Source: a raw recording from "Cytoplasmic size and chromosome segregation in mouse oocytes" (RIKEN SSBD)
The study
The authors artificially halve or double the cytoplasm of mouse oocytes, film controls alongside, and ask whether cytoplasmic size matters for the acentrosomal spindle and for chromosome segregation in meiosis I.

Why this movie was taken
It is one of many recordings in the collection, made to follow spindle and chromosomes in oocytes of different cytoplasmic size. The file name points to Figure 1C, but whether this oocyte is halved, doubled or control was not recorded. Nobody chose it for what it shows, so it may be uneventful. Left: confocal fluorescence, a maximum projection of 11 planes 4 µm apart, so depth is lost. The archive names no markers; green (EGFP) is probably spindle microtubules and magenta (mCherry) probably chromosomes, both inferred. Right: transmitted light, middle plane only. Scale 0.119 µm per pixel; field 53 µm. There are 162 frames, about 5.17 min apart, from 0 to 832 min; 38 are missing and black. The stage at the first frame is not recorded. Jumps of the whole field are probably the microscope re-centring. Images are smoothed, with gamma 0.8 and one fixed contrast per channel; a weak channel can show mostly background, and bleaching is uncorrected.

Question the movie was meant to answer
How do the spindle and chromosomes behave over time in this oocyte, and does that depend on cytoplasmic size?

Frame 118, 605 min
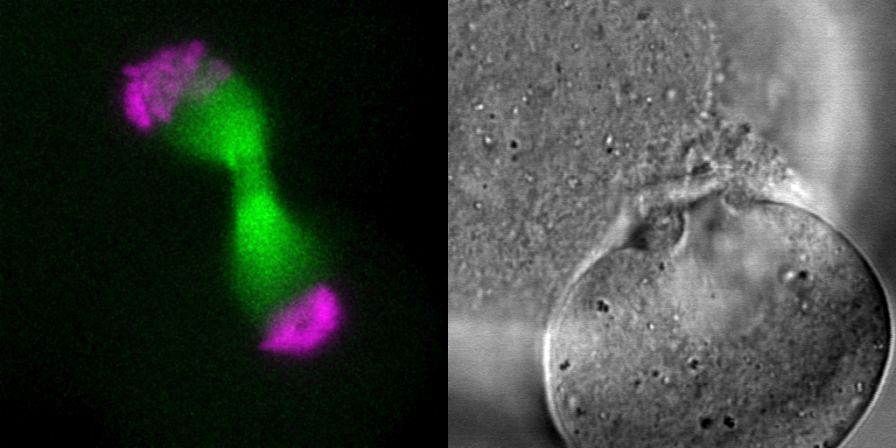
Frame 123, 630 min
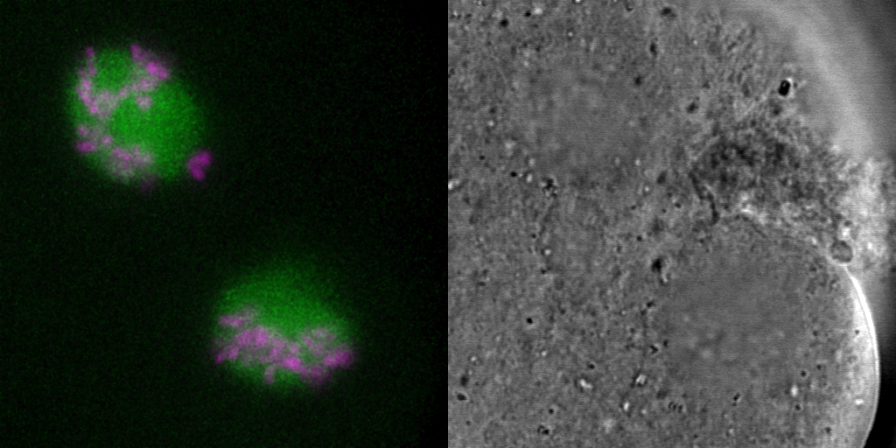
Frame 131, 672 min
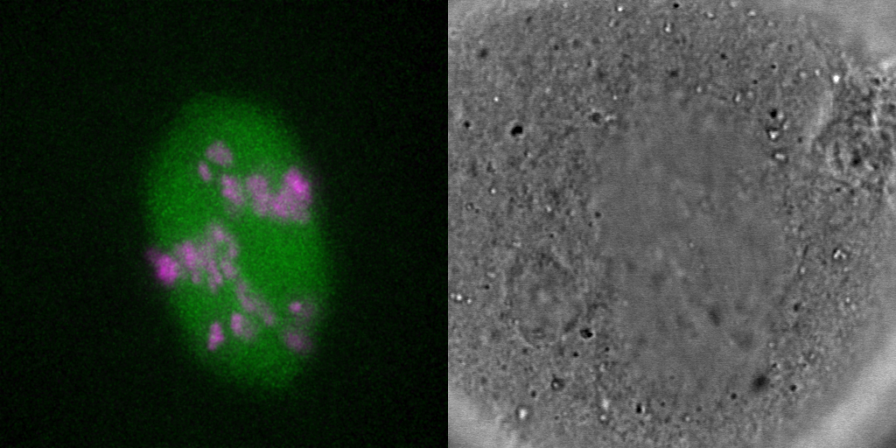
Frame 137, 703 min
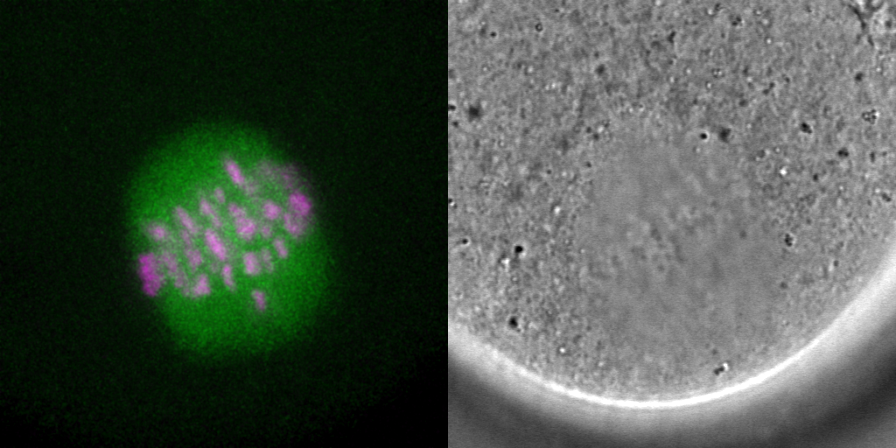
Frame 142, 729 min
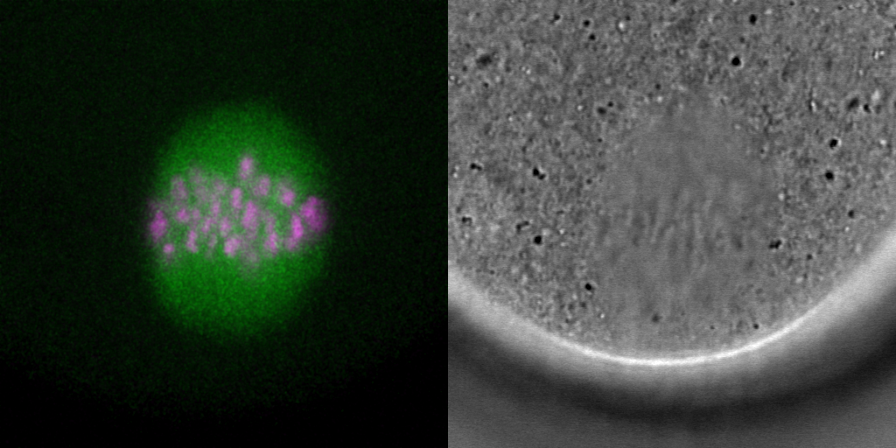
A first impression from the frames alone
Two meiosis II spindles join nearly end to end yet resolve into one bipolar spindle with one belt. Two separate microtubule masses at 630 min meet tip to tip by 646-651 min, form one ovoid of about 40 µm, and shorten to about 29 µm with one belt by 692 min. The final axis lies roughly along the line that joined the two masses. End-to-end joining puts two inner poles in the middle, so these must be dissolved, slid outward or never fully formed, while two chromosome groups converge on one equator. Pole removal within about 40 min in a cell without centrioles is a stronger event than simple overlap of arrays. Kinesin-5, dynein or loss of immature poles are possible causes; none is labelled.

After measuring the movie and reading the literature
Two egg spindles meet end-on, merge into one
In one mouse egg that failed to pinch off its first polar body, the two spindles that formed in the shared cytoplasm met tip to tip and, within about 40 minutes, became one broad spindle with all chromosomes in a single belt.

What cannot be tested comes first: no pole, motor or 3D fibre data exist, the frames in which overlap began are black (128-129), and my image tests for sliding came out negative or unreadable. The mechanism is therefore open. The event itself is clear, in one oocyte.

This oocyte completes anaphase I and pushes out a large bulge, but the furrow regresses between about 610 and 630 min. Both chromosome sets remain in shared cytoplasm and each gathers microtubules; that this is meiosis II is inferred from timing. At 631 min the bodies are 16-18 um long with chromosome groups 34 um apart. By 646 min they are about 29-30 um long and meet tip to tip; at 651 min they form one outline at least 56 um long with a slight waist. By 667 min there is one ovoid, 39.8 x 19.6 um, and by 693 min a body of 26.4 x 23.6 um with one belt, stable to 832 min.

Could the projection have produced it? Not the fusion: two bodies become one, and the single spindle lasts about 140 min. The end-on look could hide some depth offset, but both clear zones lie in the single transmitted plane at contact. Missing frames could hide a brief intermediate. Apparent volume rests on a projected outline.

The reader's step from end-on contact to pole removal is not shown. Telescoping needs no pole loss and fits the near one-for-one fall of separation with length and the absence of halved volume. But inner-half dissolution predicts the same slope, volume varies by 30%, the sideways passing of chromosome groups is not significant, and a lone polar-body spindle in another movie also compacts from 39 to 23 um without fusing. I put telescoping at 45%.

Size gives one firmer fact. At one threshold, the merged spindle is 4700-5230 um3, similar to this oocyte's own meiosis I spindle (4560-4870); in L5 the spindle halves from meiosis I to II (3870-4730 to 2050-2290), and in L7 it falls less (2330-3490 to 1500-1860). So the merged spindle is about twice a single meiosis II spindle, as expected from two sets. Its length is near theirs, but it is shorter than its own meiosis I spindle.

In 0 of 3 other movies is there fusion, and 0 of 3 have failed cytokinesis. Spindle merging is known: bovine zygotes (PMC8563290) and, as cited in PMC3762337, dynein-driven fusion. What remains new is the end-on geometry in a mouse oocyte after polar body failure, n = 1. The source paper's full text was unavailable.

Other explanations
1. Inner half-spindles and poles dissolve, outer halves close up (the reader's pole removal): same slope; would lose mass unless regrown, and no dip is seen, but frames 128-129 are missing. About 20%. 
2. Inner poles never mature, arrays simply reorganise as one around all chromosomes: the bodies at 631 min are only 16-18 um and chromosomes are unaligned at contact; the lone L20 spindle shows such arrays change shape freely. About 35% as the main route. 
3. Spindles side by side in depth, end-on only by projection: both clear zones lie in one transmitted plane at 646-651 min, against it; partial depth offset not excluded. About 10%, overlapping with the others. 
4. Artefact (re-centring, display, spliced frames): rejected as source of the fusion; transmitted light follows the fluorescence and the single spindle persists about 140 min. 
5. More than two poles at the end: the outline is a barrel with one belt, but no pole marker exists; cannot be excluded.

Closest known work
Nearest opened: PMC8563290, bovine zygotes: two spindles form in one cytoplasm, align axes in parallel and merge into a rounded, broad-poled metaphase spindle; it cites dual spindles that align in mouse zygotes. Same: separate arrays merge, broad result. Differs: mitosis, centrosomes present, axes aligned in parallel rather than tip to tip. PMC3762337 opened: states that dynein drives fusion of two closely positioned spindles into one bipolar spindle in extract (citing Gatlin 2009, PMC2709244, not open; whether it covers tip-to-tip geometry was not checked). PMC3878103 (32), PMC5268449 (31), PMC10979585 (34), PMC4103861 (35), PMC3179692 (33), PMC7253481 (22): opened by keyword; passages shown do not describe two meiosis II spindles fusing. Left as new: end-on geometry in a living mouse oocyte after failed polar body cytokinesis, one case.

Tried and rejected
Withdrawn from my first report: that chromosome groups move to opposite sides of the axis. It came from two-cluster fitting and failed a blob bootstrap (significant only in frame 134, 4.0 um, 95% 0.5-7.5, where group identity is lost and the belt is oblique). Also weakened: 'volume conserved' (varies 30%) and 'length normal, width in excess': against this oocyte's own meiosis I spindle (28.8-29.8 x 17.1-17.7 um, 4560-4870 um3) the merged spindle (22.8-25.0 x 19.2-20.1 um, 4700-5230 um3) is shorter, wider and of similar volume; controls are other oocytes of unknown cytoplasmic size. Structure tensor uninformative: coherence mostly below 0.1 even where the belt shows a clear axis. Outline centreline offset under about 1 um, uninformative. First profile script crashed on the gap, redone in 17. Segmentation of L7 failed in frames 133-161. Single-length 25 um model predicts separations 14.8, 9.7, 2.3, 1.4 against 14.2, 9.3, 6.0, 1.8 (third poor), and does not discriminate routes.

